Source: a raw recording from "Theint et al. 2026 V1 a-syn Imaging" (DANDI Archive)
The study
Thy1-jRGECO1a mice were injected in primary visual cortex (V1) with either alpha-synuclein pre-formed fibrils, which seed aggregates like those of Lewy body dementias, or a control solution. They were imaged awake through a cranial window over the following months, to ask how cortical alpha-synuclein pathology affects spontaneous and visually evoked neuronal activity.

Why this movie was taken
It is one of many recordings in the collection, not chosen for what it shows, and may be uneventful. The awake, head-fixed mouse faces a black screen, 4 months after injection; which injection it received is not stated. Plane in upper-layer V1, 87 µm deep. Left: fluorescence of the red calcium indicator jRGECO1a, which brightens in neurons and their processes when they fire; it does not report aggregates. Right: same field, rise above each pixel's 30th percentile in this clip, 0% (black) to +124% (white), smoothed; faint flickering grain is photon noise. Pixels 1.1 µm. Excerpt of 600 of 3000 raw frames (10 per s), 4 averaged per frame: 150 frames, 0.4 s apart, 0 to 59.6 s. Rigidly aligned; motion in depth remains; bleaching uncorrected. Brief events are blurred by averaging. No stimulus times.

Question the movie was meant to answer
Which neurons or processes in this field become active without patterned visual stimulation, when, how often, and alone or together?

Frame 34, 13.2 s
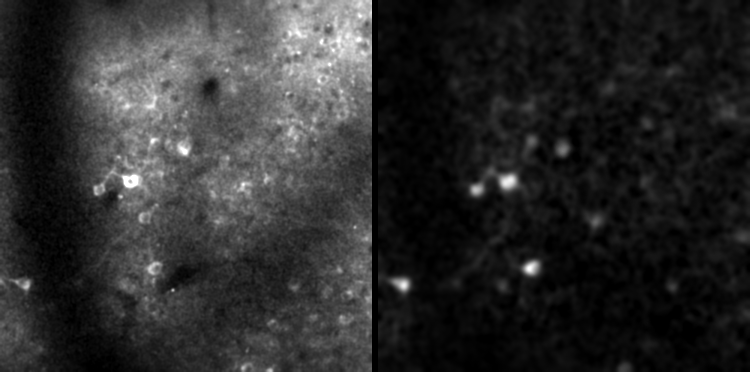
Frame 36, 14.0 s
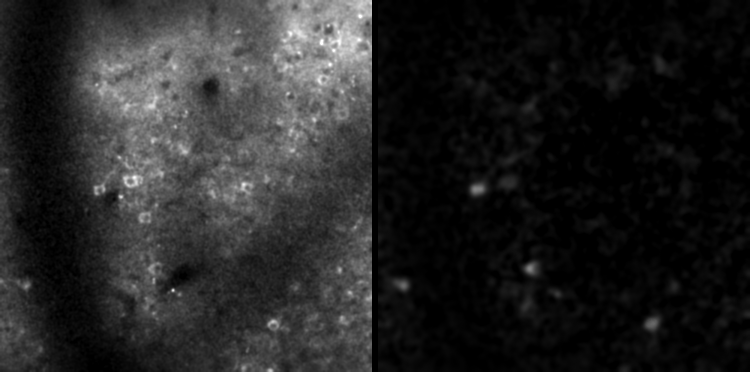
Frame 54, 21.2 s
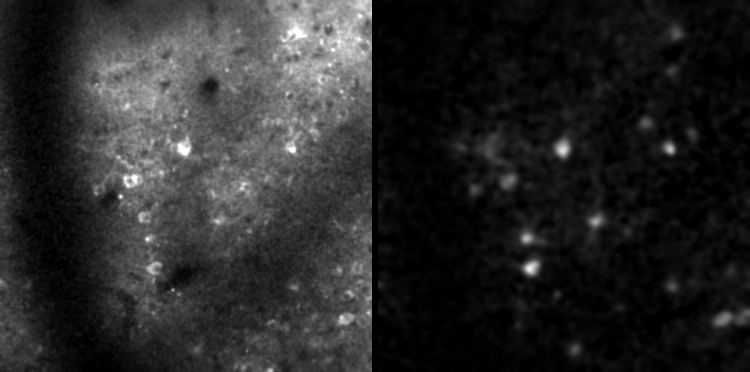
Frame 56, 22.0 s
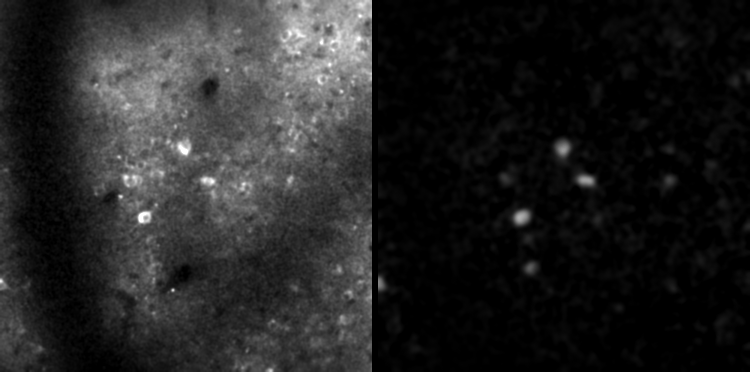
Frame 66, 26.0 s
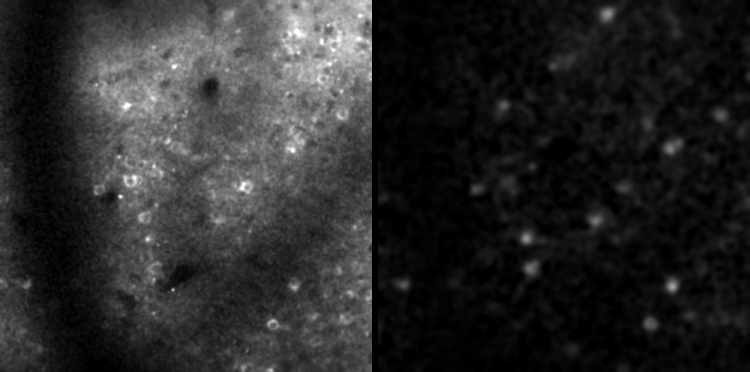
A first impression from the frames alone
The scattered groups look like partial replays of one core set of neurons. Seen: much the same bodies light at 13.2-13.6, 20.4-21.2, 26.0 and 37.6 s, with smaller subsets at 43.6 and 49.2 s. The soma beside the lower vessel and the central body return almost every time. The cell across the shadow is strong at 13.2 and 37.6 s, weak at 26.0 s and missing at 21.2 s. The notes treat these episodes as separate groups and remark on only one repeated pair. Known from other work: awake cortex can reactivate recurring ensembles without a stimulus. Inference: a weakly bound assembly recruited by shared input fits, and members tens of micrometres apart are unlikely to be only light spread. The earlier shuffle tested overall co-activity, not whether the same members return, so its weak result does not exclude this.

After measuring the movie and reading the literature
A loose group of neurons repeatedly fires together
In an awake mouse facing a black screen, 4 to 7 of the same 7 scattered cell bodies in the visual cortex lit up together in 4 of the 10 largest bursts within a minute, and the seven were still coupled, more weakly, in one other recording of the same spot; what drives them together is untested.

What speaks against the reading comes first. 'One core set' fails: the seven named cells were picked by eye, their co-event count only equals the best set available in shuffled data, and the best-correlated set in the whole clip contains none of them. 'Replay' needs firing order, which 0.4 s averages cannot give and which was not tested. Regressing background signals cuts the coupling from 0.41 to 0.14, or 0.26 when background near the cells is left out, both above random 99%. Nearly all coupling sits in four episodes.

What is seen is narrower and holds. Of the ten largest bursts, four (13.2, 21.2, 26.0 and about 38 s) carry five, four, six and seven of the seven bodies; the other six carry two or none. The cell across the vessel shadow is silent at 21.2 s while others rise, and members lie up to 296 um apart, so simple light spread is unlikely.

Membership recurs beyond what busy cells and big bursts would give. With every cell's and burst's counts fixed, overlap is 1013 against a null maximum of 801, also with sparser regions and without the seven. Of 11 regions active in at least two of three early episodes, 9 return in a held-out one, against 15 of 86 others; they are silent in two other bursts. The same seven, in one independent grating recording of this plane, still correlate at 0.21, above 3000 activity-matched sets, though only 10 of 21 pairs do so singly and one event carries much of it. 

Focus change is unlikely: static landmarks do not follow the group, but the background looks slightly different at about 38 s. The cause is untested. Background brightness rises with the group, which favours a common drive such as arousal or running over local wiring; no behaviour or treatment identity was supplied, so pathology cannot be invoked.

Elsewhere, recurrence of whole bursts is clear in none of the five other movies, and a set chosen on one half holds in the other, in both directions, in two, one of them with gratings. I claim nothing beyond this field of one mouse.

The source paper could not be opened; the record says nothing of this. The nearest paper opened, PMC8376248, already shows spontaneous V1 ensembles with stable core cells and rotating members over weeks. What is left as new is another instance. The finding is real in its limited form, overstated in 'core' and 'replay', and ordinary. All 3000 raw frames with running and pupil would decide between shared drive and local assembly.

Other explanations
1. Common drive (running, whisking, arousal, eye movement) to a subset. About 50%. For: background brightness outside ROIs rises with the core (r 0.48; 0.44 beyond 40 px) and is +1.3 to +2.3 SD in the episodes. Not testable: no behaviour supplied.
2. Local recurrent assembly. About 30%. Not separable from 1; inference only.
3. Neuropil or spread light. About 8%. For: ring traces correlate 0.45-0.81; regressing brightness, sharpness, similarity and 5 background components drops core r from 0.41 to 0.14, or 0.26 if background within 40 px of the core is excluded (time-shifted regressors: 0.42). Against: both still exceed random 99% (0.08, 0.10), the 0.26 exceeds all 2000 random sets, survival of up to 1.3x subtraction, and the across-shadow cell is silent at frame 54. Those components may carry the cells' own processes, so this bounds the effect and does not settle it.
4. Depth motion. About 5%. For: background similarity to the mean dips at frame 96 (-3.4 SD), 34 (-1.8) and 66 (-1.4), and correlates -0.35 with the core. Against: 66 static landmarks do not follow the core (r -0.01; -1.9 to +1.5 SD at episodes), nor do the bright speck by the cluster, the dark hole or the lower vessel (|r| up to 0.03); a second speck does weakly (r -0.31). Regressing sharpness and similarity leaves 0.37.
5. Busy cells in big events by chance. Rejected for the population; not excluded for the exact seven.
6. Generic population coupling. Mostly rejected: 5th-79th percentile; r 0.37 after its removal. But sets of the 25 most coupled cells reach 0.48 at most, so 0.41 is not unique.
7. Alpha-synuclein pathology: cannot be assessed.

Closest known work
Nearest opened: PMC8376248 (Long-term stability of cortical ensembles, eLife 2021; passages read). Same: awake mouse V1 layer 2/3, spontaneous coactive groups above shuffle, stable 'core' cells and rotating members, found in spontaneous and grating-evoked sessions. Differs: GCaMP6, blue screen, six mice, weeks. Left as new: only another instance, with jRGECO1a, at 87 um, in one minute, in an alpha-synuclein study mouse of unknown treatment; no new principle.
PMC8643497 (striatal fibril seeding, S1; passages read): pairwise correlation unchanged at rest, raised during whisking. Differs: area, seeding route, no named recurring sets.
PMC13171287 (choristers and soloists, macaque V1/V4; abstract only): the population-coupling rival.
PMC11015011 (V1 onsembles and offsembles; abstract only): stimulus-evoked ensembles.

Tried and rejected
- Could the processing have made it? Averaging 4 raw frames (0.4 s) blurs onsets and merges near-coincident firing, so 'together' means within about 0.4-1.2 s; it raises apparent simultaneity but cannot choose the same cells. The dF/F baseline and smoothing of the right panel were avoided by using the left panel. The two halves of this 60 s excerpt (600 of 3000 raw frames) test only short persistence; the excerpt may be unusually active. No projection in depth is used.
- Repeated frames, saturation, lateral drift: not relevant.
- Depth motion: tested with sharpness, similarity, static landmarks; a similarity dip at frame 96 remains unexplained.
- Duplicate ROIs of one neuron: recurrence holds at 20 and 30 px spacing.
- Activity-unmatched random sets: repeated with matching, same answer.
- One episode driving all: survives dropping any of three, mostly lost without all four.
- Unexpected: in the black-screen clip the core has 7.5x mean power at a 4 s period (grating clip 4.8x). Its coarse autocorrelation shows no peak at 4 s, and single cells reach 6.6-9.4x, so I read this as a few irregular events; not pursued.
- Not run: raw 10 Hz traces, all 3000 frames, firing order, running or pupil (not supplied).

